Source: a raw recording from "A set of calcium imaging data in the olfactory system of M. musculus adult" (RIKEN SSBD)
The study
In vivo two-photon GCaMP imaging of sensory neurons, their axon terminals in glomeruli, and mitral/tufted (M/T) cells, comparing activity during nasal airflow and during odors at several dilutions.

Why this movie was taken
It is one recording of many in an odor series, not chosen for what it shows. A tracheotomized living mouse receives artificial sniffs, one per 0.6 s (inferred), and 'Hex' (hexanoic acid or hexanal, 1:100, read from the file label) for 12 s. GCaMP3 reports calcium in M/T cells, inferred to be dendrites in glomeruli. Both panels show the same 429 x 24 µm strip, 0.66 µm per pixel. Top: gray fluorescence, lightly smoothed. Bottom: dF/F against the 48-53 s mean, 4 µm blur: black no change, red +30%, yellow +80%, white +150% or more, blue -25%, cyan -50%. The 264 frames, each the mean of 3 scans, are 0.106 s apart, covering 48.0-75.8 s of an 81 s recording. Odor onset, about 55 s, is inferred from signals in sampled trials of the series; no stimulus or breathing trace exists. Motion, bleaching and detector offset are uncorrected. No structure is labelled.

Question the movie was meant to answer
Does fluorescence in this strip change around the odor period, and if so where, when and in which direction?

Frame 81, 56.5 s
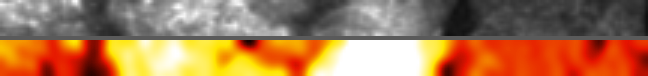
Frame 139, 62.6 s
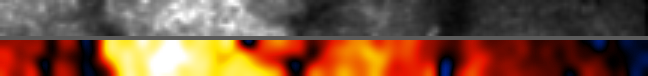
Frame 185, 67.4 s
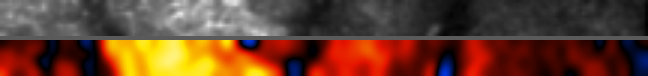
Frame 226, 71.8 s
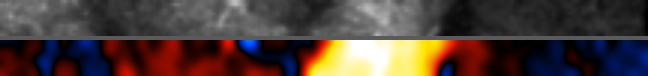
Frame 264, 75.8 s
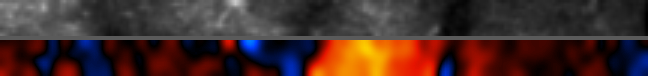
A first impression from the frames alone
The far neuropil brightens at odor offset while its bright neighbour is silent. Seen: the far neuropil rises over most of its width to about 27% near 67.7 s and is clearly brighter at 67.8 s than at 67.4 s, while the adjacent smaller territory is near its minimum and the larger one is falling. It fades by 68.6 s, before the smaller territory peaks. Earlier notes report the rise in the three repeats. Inference: these M/T cells may be disinhibited when the active glomeruli stop, or their weakly tuned receptor may answer a changing concentration. Out-of-focus light from the neighbour fits poorly because that neighbour is dark. A focus change is possible but should not recur at the same time in every repeat unless the valve moves the tissue.

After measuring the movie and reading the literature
One glomerulus-like patch flashes as odor ends
In four of four repeat recordings from one mouse, a weakly responding patch of the olfactory bulb brightens briefly on the first artificial sniff as the odor ends, the same sniff that its strongly responding neighbour skips; why this happens was not tested.

The cause could not be tested: there was no blank valve, no other dilution, no manipulation of inhibition and no calcium-independent channel. What can be shown is the event itself.

As odor ends, the weakly responding far neuropil brightens once. In the main movie it goes from +9% to +22% at 67.68 s and back to +8% by 68.1 s, while the small neighbour nears its minimum and the large territory falls. The reader's 27% is a local value. All four trials of this field show it, peaking at +18 to +29%, more prominent than any compared moment, odor onset excluded. Four such rises on one sniff exceed all 20,000 random-time draws. In the main trial alone the margin is narrow, and a higher peak occurs at 64.8 s.

The rise falls on one artificial sniff. The small territory skips that sniff in four of four trials, and the far step is the largest of 26 sniffs in four of four.

Could processing create it? The rise is present in raw gray, so dF/F is not its source, and it is measured against adjacent frames, so slow baseline drift is not either. Blur mixes in neighbours that are falling. Averaging three scans hides timing below 0.1 s but does not create a 0.4 s rise. The short excerpt cannot create it either. Motion jerks elsewhere give no far rise, although movie 9 jerks just before its bump and one of its fixed spots brightens. Axial motion is unlikely, not excluded.

Release from inhibition is my first choice. Far sniff locking falls during odor in three of four trials, and larger neighbour peaks go with smaller far steps in all four, though weakly. Against it, locking hardly falls in the main trial and stays low after odor, and the far area is not suppressed below baseline on average. The left neuropil still responds on that sniff, so residual, diluted odor may drive the far area directly. Its step slightly exceeds that of the previous sniff in four of four trials, so a valve airflow pulse also remains open.

The source paper was not found. The nearest paper opened reports M/T cells that respond to concentration decrements sniff by sniff; another shows juxtaglomerular OFF responses. What is left as new is a whole territory responding on one washout sniff that its neighbour skips, in one field of one animal.

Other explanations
1. Washout dilution with non-monotonic or decrement-preferring drive (about 0.25). FOR: the left neuropil still gives a full sniff response on that sniff and loses it afterwards; the large one still gives a small response, so the sniff probably still carries odor. AGAINST: no concentration trace or other dilution; not tested. Could act together with released inhibition.
2. Valve airflow or pressure pulse, or contaminant (about 0.18). FOR: fixed timing (12.38-12.48 s after odor onset); weak far airflow locking. The left step on that sniff is larger than on the sniff just before in 4 of 4 (0.089 vs 0.088, 0.068 vs 0.040, 0.115 vs 0.080, 0.033 vs 0.009) and larger than the last three in 2 of 4, so a modest general increase is not excluded. AGAINST: the small territory has no peak and the large a reduced one. Needs a blank trial.
3. Axial motion or focus (about 0.07). FOR: valve events can move tissue; movie 9 jerks shortly before; one small fixed spot brightens in movie 9 (0.272 to 0.319, staying up) and slightly in movie 7. AGAINST: jerks elsewhere give no far bump; texture kept (r 0.92-0.96); 3 of 4 trials have no jerk near it. No second channel.
4. Scattered light from the neighbours (below 0.03): both are falling or at minimum.
5. Chance event (below 0.02): see random-time draws. Comparable isolated events exist, but not on one common sniff.
6. Processing artefact (below 0.02): see full report.

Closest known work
Nearest: PMC6397952 (opened, passages read): a subset of mouse M/T cells responds sniff by sniff to concentration decrements. Same: M/T response as odor falls, within one sniff. Differs: concentration steps, spikes, no glomerular space. Left as new: a whole neuropil territory doing so on one washout sniff that its neighbour skips.
PMC3578271 (opened, passages read): juxtaglomerular OFF calcium responses locked to stimulus end. Differs: single cells near glomeruli, not an M/T territory.
PMC3610170 (opened, passages read): apparent offset responses in M/T imaging of awake mice caused by sniff bursts. Differs: here sniffs are artificial and regular (inferred).
PMC8127944 (opened, passages read): allows for post-plume rebound excitation, citing other work.
PMC11908152 (opened, passages read): suppressed and non-monotonic M/T glomeruli; supports plausibility of two readings; no offset transient in those passages.
PMC8059884, PMC4219419 (opened, passages read): diverse time courses, fast tufted on/off kinetics; no matching event in those passages.
PMC6367436, PMC4801895 (not opened; search results): lateral inhibition of M/T cells.

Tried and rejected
- Display, splice or colour-scale artefact: no duplicate frames, negligible saturation; rise also in raw gray.
- Scattered light: wrong sign.
- Jerk artefact: jerks elsewhere give no far bump.
- Lateral drift: at most 0.25 px. The left-side shift seen at offset in 3 of 4 trials probably reflects the dimming edge of the large territory in the registration window; not proven.
- Chance: rejected by random-time draws.
- Separating valve time from sniff time: inconclusive.
- Sniff-by-sniff neighbour correlation: consistent sign, too weak to decide.
- Bump pattern against onset pattern: variable (0.06-0.47), not used.

